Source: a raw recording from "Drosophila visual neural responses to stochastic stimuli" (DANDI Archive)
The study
The authors image motion-detection neurons in the optic lobe of living fruit flies during visual stimulation. They alter ion channel expression in single cell types to ask how input timing sets the speed tuning of direction-selective T4 (light edges) and T5 (dark edges) cells. T4 receives excitation from Mi1 and Tm3 and inhibition from Mi4 and CT1.

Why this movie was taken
It is one of many recordings, here a control fly (female in the metadata) with no manipulation listed; others include Mi1 cells overexpressing the potassium channel slowpoke. One two-photon fluorescence panel (930 nm excitation) shows Mi1 axons with GCaMP6f, brighter when calcium rises. The clip runs 0 to 59.69 s, 195 frames, each averaging 4 raw frames (about 0.31 s), so faster changes are blurred. Timing assumes 13 Hz; the series header says 3 Hz, taken to be an error. Raw frames 363-1142 of 11577 are used. What the fly saw during the clip, and when, is not stored. Scale is not recorded; orientation may be rotated or mirrored. Frames appear already motion-corrected, so black margins and jumps can occur. Contrast is fixed, with 1 px smoothing; bleaching is uncorrected. Stripes or uniform flicker are probably stray stimulus light. The clip was not chosen for its content.

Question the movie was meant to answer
How does calcium in Mi1 axons vary over time and across the field in a control fly during a visual-stimulus session?

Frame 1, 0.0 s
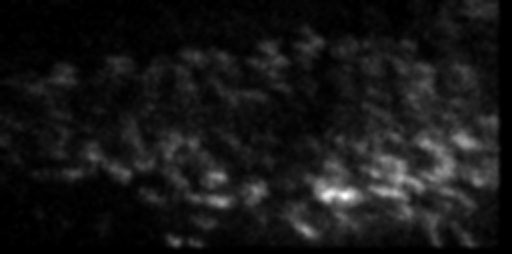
Mi1 is a columnar neuron of the fly medulla, with about one cell per column and so one per point in visual space. In other work, the lamina cell L1 releases glutamate and inhibits Mi1. Losing the glutamate-gated chloride channel throughout the circuit abolishes Mi1's light response, but losing it in one cell type does not, and GABA receptors contribute too, so the inversion to an ON response is shared across several synapses [PMC6845231]. Mi1 therefore depolarizes to brightening, mostly with graded voltage, and calcium enters its terminals. There Mi1 excites T4 with acetylcholine in layer M10. T4 compares this input with Tm3 excitation and with Mi4 and CT1 inhibition, so the speed of Mi1's rise and decay should help set which motion speeds T4 prefers. This control fly provides the unmanipulated Mi1 signal to compare with flies overexpressing slowpoke, a potassium channel expected to alter that timing.

Here, GCaMP6f fills rows of separate patches, probably varicosities of neighbouring Mi1 cells repeating column by column. Two bands, one dim and one brighter, are joined by faint neurites and probably mark different medulla layers where Mi1 arborizes; which one is M9/M10 is not certain from this frame. A few patches in the brighter band stand out strongly. They could hold more calcium, but more indicator, denser arbors or a better focal plane would look the same, so one frame cannot separate activity from baseline.

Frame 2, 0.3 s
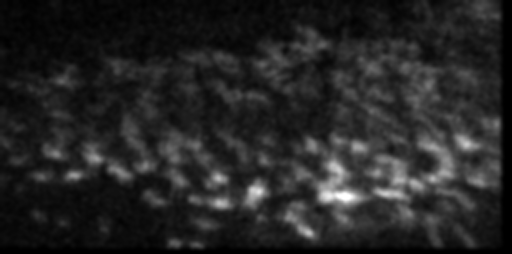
Mi1 terminals in both bands began gaining calcium within this 0.3 s step, probably because the visual display had just brightened. Nearly empty tissue, almost dark at 0.0 s, lightens everywhere at once, as stray display light would. That glow is not calcium, but it hints at when the fly saw light. Once the glow is subtracted, many varicosities still gain strongly: several in the brighter band beside the brightest pair, and several dimmer-band clusters, rise by roughly 40 to 180%. Reduced glutamate release from L1, Mi1 depolarization and opening of voltage-gated calcium channels are the likely route, with GCaMP6f adding its own delay.

The gain is uneven. The brightest pair and the curved arbor toward one end rise only about a tenth, perhaps because their high resting fluorescence leaves little relative change or because their columns saw less of the stimulus. The two bands rise together, as expected if depolarization spreads through whole Mi1 arbors. Some sharpening of focus may add to the gain, so the next moments should show whether the rise continues and then decays.

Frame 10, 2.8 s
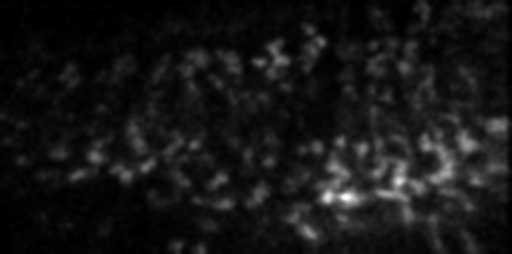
Mi1 cells across the field gave a brief, nearly synchronous calcium response, probably to the whole display lighting up. Stray light fills the empty tissue from 0.3 to 2.2 s and is gone by 2.5 s, which suggests a bright period of about two seconds. With that glow subtracted, varicosities in both bands and the neurites joining them still peak together at about 0.6 s, with no clear order from column to column.

By 1.2 s most had dimmed while the glow continued, and terminals in the middle of the brighter band fell below their starting level. Terminals beside the brightest pair and at the end of the row away from the curved arbor stayed raised until about 1.8 s. This resembles the transient followed by a plateau that Mi1 shows to full-field flashes in other flies [PMC6845231], although here the plateau differs between columns. A few dimmer-band clusters rose again at 2.2 s.

After the glow disappeared, most terminals faded to their lowest level by 2.8 s. Mi1 is known to hyperpolarize when light decreases [PMC6079023], so this drop probably includes a response to light going off. The brightest pair remains strong throughout, and tissue movement softens some frames, so depth may exaggerate single peaks.

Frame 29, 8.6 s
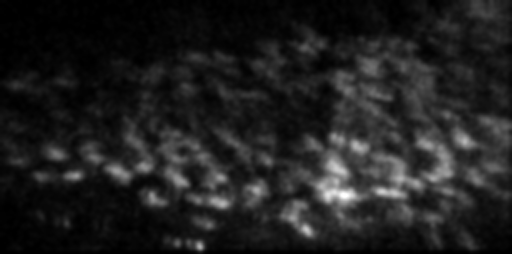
Mi1 terminals in many columns probably regained calcium after the earlier decline. The cleanest comparison uses the sharply resolved moments: from 2.8 to 3.7 s, varicosities on both sides of the brighter band rose, and they were again strong at 6.8 s. The brightest pair changed little, so a uniform increase in stray light fits poorly; high baseline indicator or near-maximal display brightness could hide its response. Renewed depolarization, perhaps from local brightening, is a plausible cause.

The rise was not shared by every compartment. One cluster in the dimmer band was bright at 3.7 s but weaker by 6.8 s, while many terminals in the other band stayed high, consistent with different local inputs or a small depth change.

Between these moments, and especially by 8.6 s, tissue motion smears varicosities into neighbouring neurites. The hazier neurites therefore do not by themselves show calcium spreading along axons, and the apparent dips at 4.6 to 5.5 s cannot be read as repolarization.

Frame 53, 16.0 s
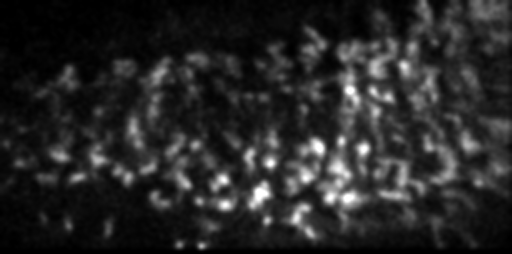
Mi1 cells took up calcium one group of columns after another between 15.1 and 16.0 s, as if a bright feature were crossing their receptive fields. Signal summed over whole regions, which smear does not remove, rises slightly first around the curved arbor and the nearby end of the field at about 15.1 to 15.4 s. Dimmer-band varicosities between there and the middle, and brighter-band terminals beside the brightest pair, strengthen next. By 16.0 s the beaded neurites between the bands have roughly tripled. A depth change should affect columns together or in a fixed pattern, so this ordered spread favours local depolarization, probably from brightening that moves through visual space.

The bands and the neurites between them respond in the same episode, which fits graded depolarization spreading through whole arbors, although single cells cannot be traced. Columns near the far end of the row also rise, while many in between and the brightest pair change little. Background tissue stays dark, so stray light fits poorly.

Earlier, signal across both bands grew by about a fifth until roughly 12 s and was lost again by 14.5 s, a slow change shared too widely to assign to any columns.

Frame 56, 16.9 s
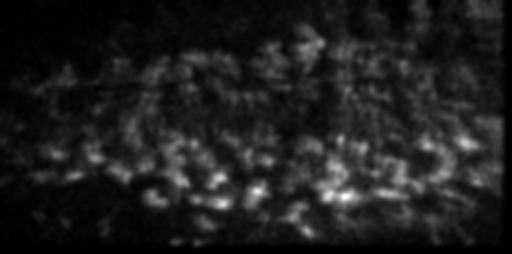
The calcium signal passed through the last columns of its path and then left nearly all of them, so each Mi1 cell's response was a transient of about 0.9 s. By 16.6 s the beaded neurites and varicosities nearer the curved arbor were already falling, while one dimmer-band cluster toward the middle was only then reaching its peak. From the earliest to the latest responding columns the peaks are spread over about one second. That handover fits a moving bright feature better than tissue shifting in depth: cells it has left repolarize, close their calcium channels, and pump and buffer calcium, while cells it has just reached still take calcium up. GCaMP6f's own decay means that the true fall may be faster.

In the middle, the brighter band peaked a few tenths of a second before the dimmer band above it. The two layers could differ in timing, but the cells run obliquely, so the same place along the row may belong to different columns in each band.

By 16.9 s most of the responding columns are back near their earlier level. Softer detail and tissue displacement exaggerate the fading of thin neurites, but the summed signal falls too, so most of the loss is probably calcium.

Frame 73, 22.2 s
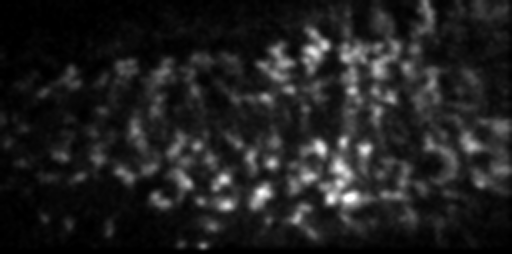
A new calcium rise began in Mi1 cells at the middle of the dimmer band, the place where the response at 16 s ended. After several seconds at a lower, steady level, signal grew there slightly at 21.8 s. By 22.2 s two neighbouring dimmer-band clusters had risen by roughly half to a full doubling, together with the neurites running toward the brighter band. Brighter-band terminals below them rose less, the brightest pair hardly changed, and the curved arbor was still weak.

Starting from the opposite side suggests that brightening is now reaching these points in visual space first. Relief from L1's inhibition in a few adjacent Mi1 cells would depolarize them and admit calcium. The empty tissue stays dark, so stray light fits poorly. A process newly visible beyond the dimmer band was also strong at 16.0 s, so it may belong to responding cells rather than mark a new depth, though a small shift cannot be excluded.

Between 17.8 and 21.2 s smear softens many moments, but the summed signal shows no comparable event, so a large shared response was probably not missed. The looped and curved arbors declined gradually over this time, through slow calcium loss or tissue drift.

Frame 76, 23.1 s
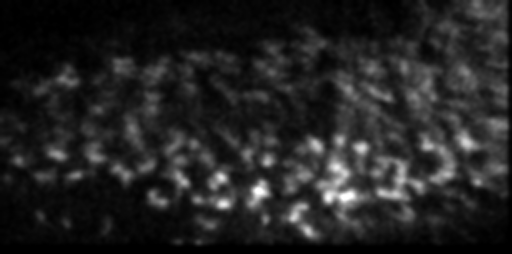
The calcium rise moved on from the middle of the dimmer band toward the curved arbor, in the reverse order of the response at 16 s. The dimmer-band clusters that led at 22.2 s were already near baseline by 23.1 s, the beaded neurites had peaked at about 22.5 s, and the looped and curved arbors were now rising. The same columns responded in both episodes, and their timing is closely mirrored: those that came first at 16 s came last here. Tissue alternating between depths would not readily produce a graded sequence and then its reversal, so a bright feature crossing visual space in the opposite direction is the better explanation, although the stimulus itself is not recorded.

As each cell is left behind, repolarization ends calcium entry, and pumping and buffering return the signal within about 0.9 s. Columns toward the far end of the row also rose, reaching the extreme end last.

Smear at 22.5 and 22.8 s blurs single varicosities but leaves the summed signal of each group readable. Oblique neurites now visible near the curved arbor may belong to the responding cells, though some depth shift could add to them.

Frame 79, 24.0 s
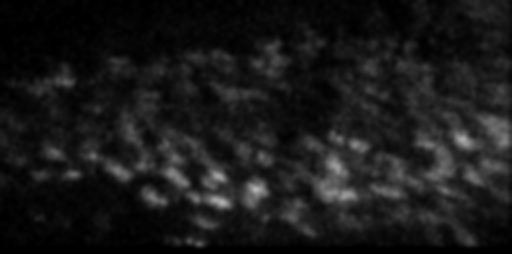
Mi1 cells at the curved-arbor end completed the sequence, while most others lost more calcium than they had just gained. The curved arbor peaked at about 23.4 s and was only then starting to fade. By 23.7 s the beaded neurites, the dimmer-band varicosities, the cluster beside the brightest pair and the pair itself had all dropped below their level before the event. Repolarization and calcium clearance explain the return to baseline; an undershoot would need added inhibition or darkness behind the bright feature, and Mi1 is known to hyperpolarize when light decreases [PMC6079023].

One dimmer-band cluster held steady, and middle brighter-band terminals fell only slightly, so columns probably differed in what they received. The pair had seemed nearly fixed, so its drop of about a third suggests that its brightness is not baseline indicator alone.

A shift in depth remains possible, because the pair had not followed the earlier responses and now dims with terminals that had. By 24.0 s motion stretches the varicosities, but the summed signal over the field is also still falling, so the decline is not smear alone.

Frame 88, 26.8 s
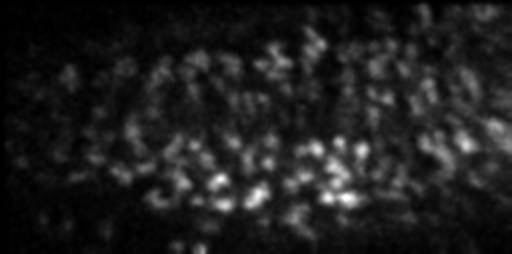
Mi1 cells across the middle of the field probably regained the calcium they had lost after the last response. Signal reached its low at about 24.6 s, grew slowly to 25.2 s and was clearly higher by 26.5 s. The bright cluster, the pair at its base and neighbouring brighter-band terminals all strengthened, and small varicosities beside the cluster, barely visible at 25.2 s, stood out and persisted at 26.8 s. The cluster and the pair return to nearly the same strength they had before the 22 s event.

The recovery is well supported, because these terminals were already brighter at 26.5 s while still smeared, and smearing should only lower their peaks. It built up over one to two seconds and nearly together across columns, unlike the ordered responses at 16 and 22 s. Renewed steady depolarization as inhibition or darkness lifts would explain it, as would tissue returning to its earlier depth.

Several dimmer-band varicosities rose slightly above their earlier level by 26.5 to 26.8 s, so a small shared response may be added to the recovery. The curved arbor changed little, and background tissue stayed nearly dark, so stray light fits poorly.

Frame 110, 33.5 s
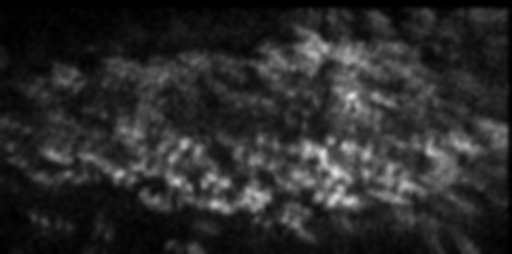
Mi1 cells began a third ordered calcium response, after several seconds with little change. Signal rose first in brighter-band terminals beside the bright cluster, at about 33.2 s. By 33.5 s it had spread to the dimmer-band cluster above them, to the beaded neurites between the bands, and along the brighter band into the looped and curved arbors. Dimmer-band columns nearer the curved-arbor end were only starting to rise. Sequential depolarization of neighbouring columns, as from a bright feature moving through visual space, would produce this. It again heads toward the curved arbor, but not by the same route as at 22 s, so the direction of motion was probably different.

Motion smears tissue at 33.5 s, yet the summed signal is about half again as high as at 32.3 s, and smearing alone cannot add signal. Empty tissue lightens slightly, so some stray light or out-of-focus fluorescence may contribute. The bright spot between the bands also lit at 16.0 and 22.2 s, so it belongs to the responding columns.

Before this, brighter-band terminals were similar at 26.8, 31.4 and 32.3 s. The curved arbor had weakened by 31.4 s, perhaps through local calcium loss, but a slow tilt of the tissue is equally likely.

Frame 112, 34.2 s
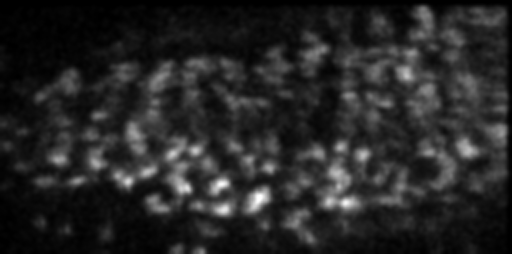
The calcium response moved out of the middle columns and toward the curved-arbor end of the dimmer band. At 33.8 s the beaded neurites beside the bright cluster and the dimmer-band varicosities nearer that end were strong together. By 34.2 s the bead had fallen by more than a third, while processes beyond the dimmer band at that end were still rising. Repolarization and calcium clearance in the columns left behind, with new entry in those just reached, would produce this. Peaks at different places are spread over about one second, and most sites stay above half height for only about 0.6 s, so this is a passing wave rather than one shared high.

The bright spot between the bands sits on a columnar neurite, and that it lights together with varicosities of both bands fits depolarization spreading through whole Mi1 arbors.

Columns toward the opposite end also rose, and the middle terminals of the row away from the pair keep a raised level at 34.2 s. Tissue shifts slightly and varicosities look broader then, so blur may exaggerate the loss in thin neurites. Decay times from a single pair of frames are therefore uncertain, and they give no good evidence that neurites clear calcium faster than terminals.

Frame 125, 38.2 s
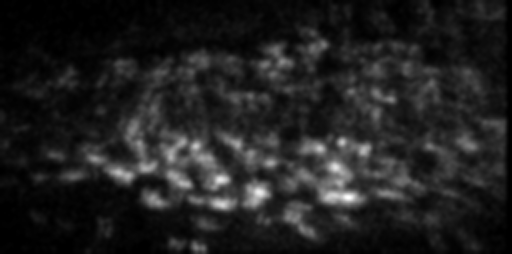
Mi1 terminals in the brighter band probably held a fairly steady calcium level for about two seconds after the wave near 33.8 s. At the sharp moments 35.4, 36.9 and 37.5 s, the brightest pair, the cluster above it and the neighbouring varicosities keep nearly the same shape and strength. Steady Mi1 voltage, with calcium entry balanced by extrusion, would give this plateau, although high resting indicator fluorescence would look similar.

The dimmer band is less constant. Some of its varicosities, together with neurites at the end of the field away from the curved arbor, weaken gradually from 35.4 to 37.5 s, and the beaded neurites above the bright cluster lose about a fifth of their signal. Processes beyond the dimmer band at the curved-arbor end fade further. Slow clearance after the wave could explain this, but so could a slight tilt of the tissue.

By 38.2 s terminals in both bands look weaker and stretched, yet the signal summed over the field is unchanged from 37.5 s. The calcium is therefore spread by motion in the image, not lost through repolarization, as in the similar moments at 34.8 and 36.3 s.

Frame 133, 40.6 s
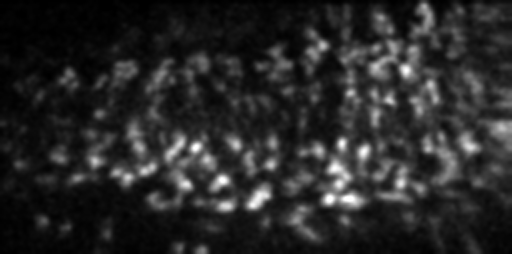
Mi1 cells at the curved-arbor end of the field took up calcium between about 39.7 and 40.6 s, while most columns toward the middle stayed near baseline. Processes beyond the dimmer band responded first and most, reaching several times their earlier signal. Dimmer-band varicosities at this end rose by more than half, the curved arbor gained about as much, and the beaded neurites toward the middle were only beginning to rise. The brightest pair and its cluster hardly changed.

This start is where the response at 33 to 34 s ended, so a bright feature may now be entering visual space from the other side. Local brightening that relieves L1's inhibition would depolarize these cells first. The rise was already visible through smear at 40.3 s, and the varicosities keep their positions in the sharp view at 40.6 s, which argues against a large depth shift.

Streaky haze near the edge may be out-of-focus fluorescence from other responding cells or a little stray light, but gaps between varicosities stay fairly dark. The weakness at 38.2 s reversed by 38.5 s, confirming motion.

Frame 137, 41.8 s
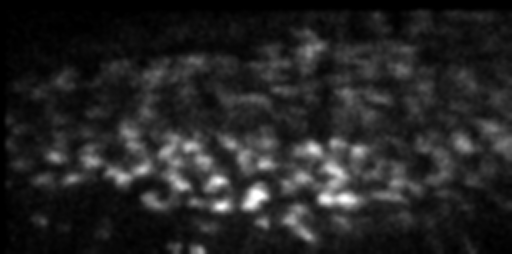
The calcium response passed from Mi1 cells at the curved-arbor end to columns beside the bright cluster, then faded. Dimmer-band varicosities at that end peaked at about 40.6 s and had halved by 41.5 s. Over the same time the beaded neurites peaked at about 41.1 s, the dimmer-band cluster toward the middle at about 41.2 to 41.5 s, and brighter-band terminals beside the bright cluster last, at about 41.5 s. The brightest pair changed little.

This order closely reverses the response at 33 to 34 s, column for column. Light leaving some points in visual space as it reaches their neighbours would produce such a handover, with repolarization and clearance on one side and new entry on the other. With the earlier reversal between 16 and 22 s, it suggests a bright feature moving back and forth along at least two directions. A tilt in depth could reveal some oblique neurites, but it would be unlikely to reproduce this timing in reverse.

By 41.8 s the responding columns are close to their earlier level. Motion smears the dimmer band then, but summed signal falls as well, so the decline is mostly real.

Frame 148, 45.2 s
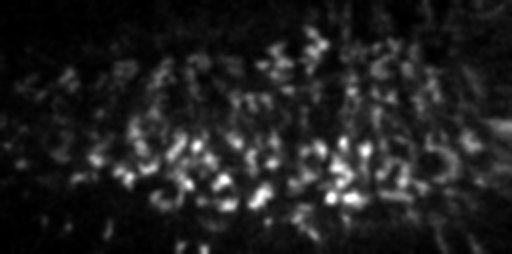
Most Mi1 terminals probably held a steady calcium level here, while a few cells in the middle columns gained calcium late. At the sharp moments 43.1, 43.7, 44.6 and 45.2 s, the brightest pair, its cluster and the other main brighter-band varicosities keep nearly the same shape and strength. Balanced calcium entry and extrusion would produce this, although high resting indicator fluorescence would look similar. The terminals' weakness at 42.5 and 44.0 s comes with smearing and reverses each time, so it is motion.

Two neighbouring dimmer-band clusters differ: little changed from 43.1 to 43.7 s, they are stronger by 44.6 s, at least in one, and clearly so in both by 45.2 s. Small varicosities between the bands also gain by 45.2 s, while dimmer-band arbors farther from the curved arbor do not. Local brightening that depolarizes a few Mi1 cells could explain this, but the weak response in brighter-band terminals leaves a small depth shift possible.

The gain does not travel to neighbouring columns, so it differs from the ordered responses ending near 41.8 s and cannot be read as another moving feature. Nothing in the curved arbor or the neurites beside the bright cluster follows it.

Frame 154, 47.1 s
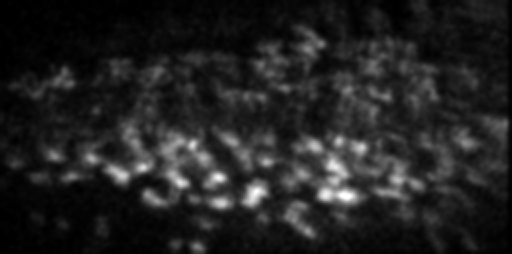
A few Mi1 cells in the middle columns were slowly losing the calcium they had gained by 45.2 s, while most terminals stayed steady. Between the sharp moments 45.2 and 46.8 s, the row of small varicosities between the bands lost about a quarter of its signal, but the two neighbouring dimmer-band clusters lost only about a tenth. Repolarization, followed by calcium pumping and buffering, would produce a gradual return, slower than the sub-second falls after the travelling responses, so these cells may have stayed partly depolarized. A small depth shift could also do this, since brighter-band terminals again show no matching change.

The brightest pair, its cluster and the neighbouring brighter-band terminals return at 46.8 s with nearly the same shape and strength, extending their plateau. High resting indicator fluorescence could still hide modest responses there. The broad dimming at 45.5 to 45.8 s, at 46.5 s and again at 47.1 s comes with smearing, while the signal summed over the field stays level. It is therefore motion, not shared repolarization.

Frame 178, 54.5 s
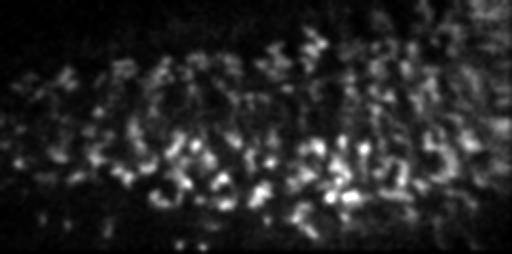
Mi1 cells around the curved arbor took up calcium from about 53.8 s, starting another local response. The summed signal of the curved arbor rose by roughly half from 53.5 to 54.2 s, through smear, and it stayed strong in the sharp view at 54.5 s. The looped arbor rose slightly with it, and dimmer-band varicosities at this end followed by 54.5 s, while the beaded neurites toward the middle had hardly begun and the brightest pair changed by less than a tenth. This end also led at 15 to 16 s and at 40.6 s, so brightening may again be entering visual space here and depolarizing these cells first.

Before this, the brightest pair and its cluster held steady, and their weakness at 49.5, 50.8 and 53.2 s was motion. However, terminals of the middle columns, neurites between the bands and some dimmer-band clusters gained slowly until about 50 to 51 s, then lost that signal by 52.9 s. The change built over two seconds or more and did not travel, so it was perhaps a slow shared change in Mi1 voltage, or a small drift in depth.

Background tissue stays nearly dark at 54.5 s, so haze near the edge probably reflects out-of-focus cells more than stray light.

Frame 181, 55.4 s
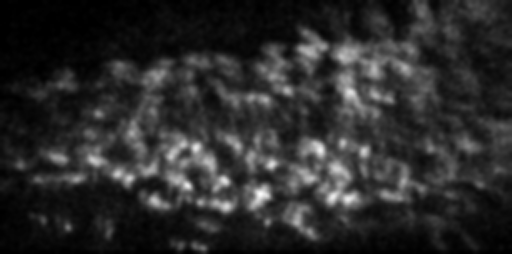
The calcium response swept from Mi1 cells around the curved arbor into the columns between it and the bright cluster. The curved and looped arbors peaked at about 54.5 s, brighter-band terminals beside the bright cluster at about 54.8 s, and dimmer-band varicosities nearer the curved arbor at about 55.0 s. The bead on the neurite below them more than doubled, peaking between 55.1 and 55.4 s. By 55.4 s the curved arbor had fallen by more than a third, while the dimmer-band cluster toward the middle was still rising. The brightest pair changed little.

A bright feature leaving some points in visual space as it reaches their neighbours would produce this handover, through repolarization and clearance in one group and new calcium entry in the next. The order repeats the response at 16 s almost site for site, so the same stimulus path may have been shown twice.

Varicosities keep their shapes and empty tissue stays dark, which argues against a large depth shift or loss of stray light. By 55.4 s smear blurs single terminals, but the summed signals still show both the fall at one end and the rise at the other.

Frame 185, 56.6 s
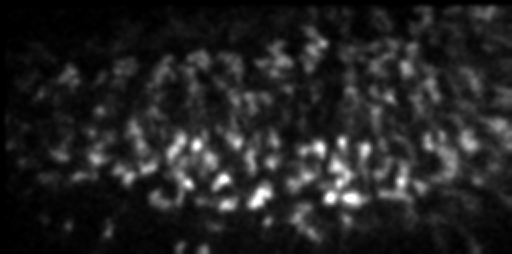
Mi1 cells in the columns between the bright cluster and the curved arbor lost the calcium they had gained, ending a transient of about a second. The bead on the neurite fell from its high at 55.4 s to near its earlier level by 56.6 s. The dimmer-band cluster toward the middle, which peaked last at 55.4 to 55.7 s, faded last too. The summed signals fall as steadily as the sharp views, so smear cannot explain the loss. Repolarization closing calcium channels, then pumping and buffering, fits this pace, with GCaMP6f adding some delay.

This completes a path from the curved arbor to the middle that took a little over one second, as at 16 s. Columns toward the far end rose and fell with it, though in a less regular order.

The curved arbor, which had dipped at 55.4 s, recovers by 56.0 s, and the brightest pair also returns. Rebound after a brief suppression behind the bright feature could do this, as could a small depth shift, and new dark margins confirm some tissue displacement. Crisper brighter-band terminals at 56.6 s may simply reflect less smear.

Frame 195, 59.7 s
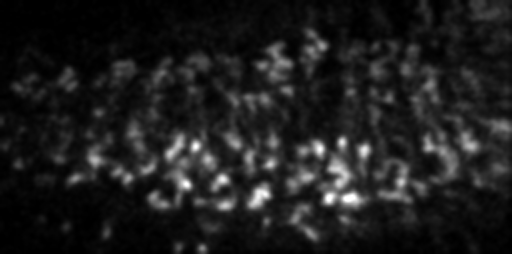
Most brighter-band Mi1 terminals ended the clip at a fairly steady calcium level. At the sharp moments 57.5, 58.2, 59.1 and 59.7 s, the brightest pair, its cluster and most other brighter-band varicosities keep nearly the same shape and strength, and the weakness at 57.2 and 58.8 s reverses each time, so it is motion. Balanced calcium entry and extrusion would give this plateau, as would high resting indicator fluorescence.

Between the bright cluster and the curved arbor, dimmer-band varicosities and neurites fade further, losing about a quarter of their remaining signal by 59.7 s, as do some middle dimmer-band varicosities. This fits continued calcium clearance without renewed depolarization, and the low level left behind resembles the dip after the response at 22 to 23 s. However, processes beyond the band fade too, while a small group of varicosities becomes visible at the opposite end and one dimmer-band cluster stays strong, so a slight tilt could do the same.

No new ordered response starts before the clip ends. The curved arbor fades only slightly while its neighbours stay weak.

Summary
Mi1 cells repeat once per medulla column. In other work, light relieves inhibition of Mi1, partly through L1's glutamate, and Mi1 depolarizes in a graded way, admits calcium and excites T4. GCaMP6f reports that calcium here as two bands of varicosities, probably two medulla layers, joined by neurites. Stray light from 0.3 to 2.2 s suggests a lit display, and Mi1 cells responded nearly together at about 0.6 s, then declined. Five later responses crossed the columns in order, near 16, 22.5, 33.5, 41 and 55 s. Each took about one second to pass, and each place stayed high for 0.6 to 0.9 s. Those at 16, 41 and 55 s ran from the curved-arbor end toward the middle; those at 22.5 and 33.5 s ran the other way. Signal dipped below baseline after 23 s and recovered by 26.5 s. Between responses, brighter-band terminals stayed fairly steady, with slow changes near 12 and 51 s. Tissue motion blurred many moments but did not alter the summed signals that show this order.

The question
The movie answers this well for pattern and poorly for cause. Mi1 calcium varied as one nearly synchronous response, probably to the display lighting up, and as five waves travelling across columns in both bands. The order at 22.5 s closely reverses that at 16 s, the order at 41 s closely reverses that at 33.5 s, and 55 s repeats 16 s (site-by-site timing correlations of -0.91, -0.96 and +0.94 in the columns from the middle to the curved arbor). Tissue moving in depth is unlikely to produce such reversals; bright features moving in several directions would. Far-end columns responded too, in a less regular order. The brightest pair and many middle terminals changed little. Averaging and depth shifts still limit amplitudes and decay times. Without stored stimulus timing the link to moving light is an inference, and one control recording says nothing about slowpoke's effect.

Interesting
1. Two forward and reverse pairs of waves, along different routes, suggest edges or bars moving along at least two axes. Mi1 itself is not known to choose a direction, so the order should simply follow the stimulus across the retinotopic map. Confidence is moderate to high. The stimulus log, or repeated edges at known speeds and directions, would test this and give columns crossed per second.

2. The brightest pair and middle brighter-band terminals changed little during waves that doubled or tripled their neighbours' signal. Their receptive fields may miss the stimulus, or high resting fluorescence may mask responses; few of the pair's pixels reached the display limit. Confidence is low to moderate. Receptive-field mapping and a calcium-insensitive marker would separate these.

3. Middle brighter-band terminals gained about half again in baseline from 4-9 s to 43-48 s, while the looped and curved arbors lost about half by 30 s and then partly recovered. Adaptation to local luminance could shift calcium this way, but opposite changes at neighbouring places also suit a slow tilt of the tissue. Confidence in a biological cause is low. Volumetric imaging with a calcium-insensitive red marker under constant light would test it.

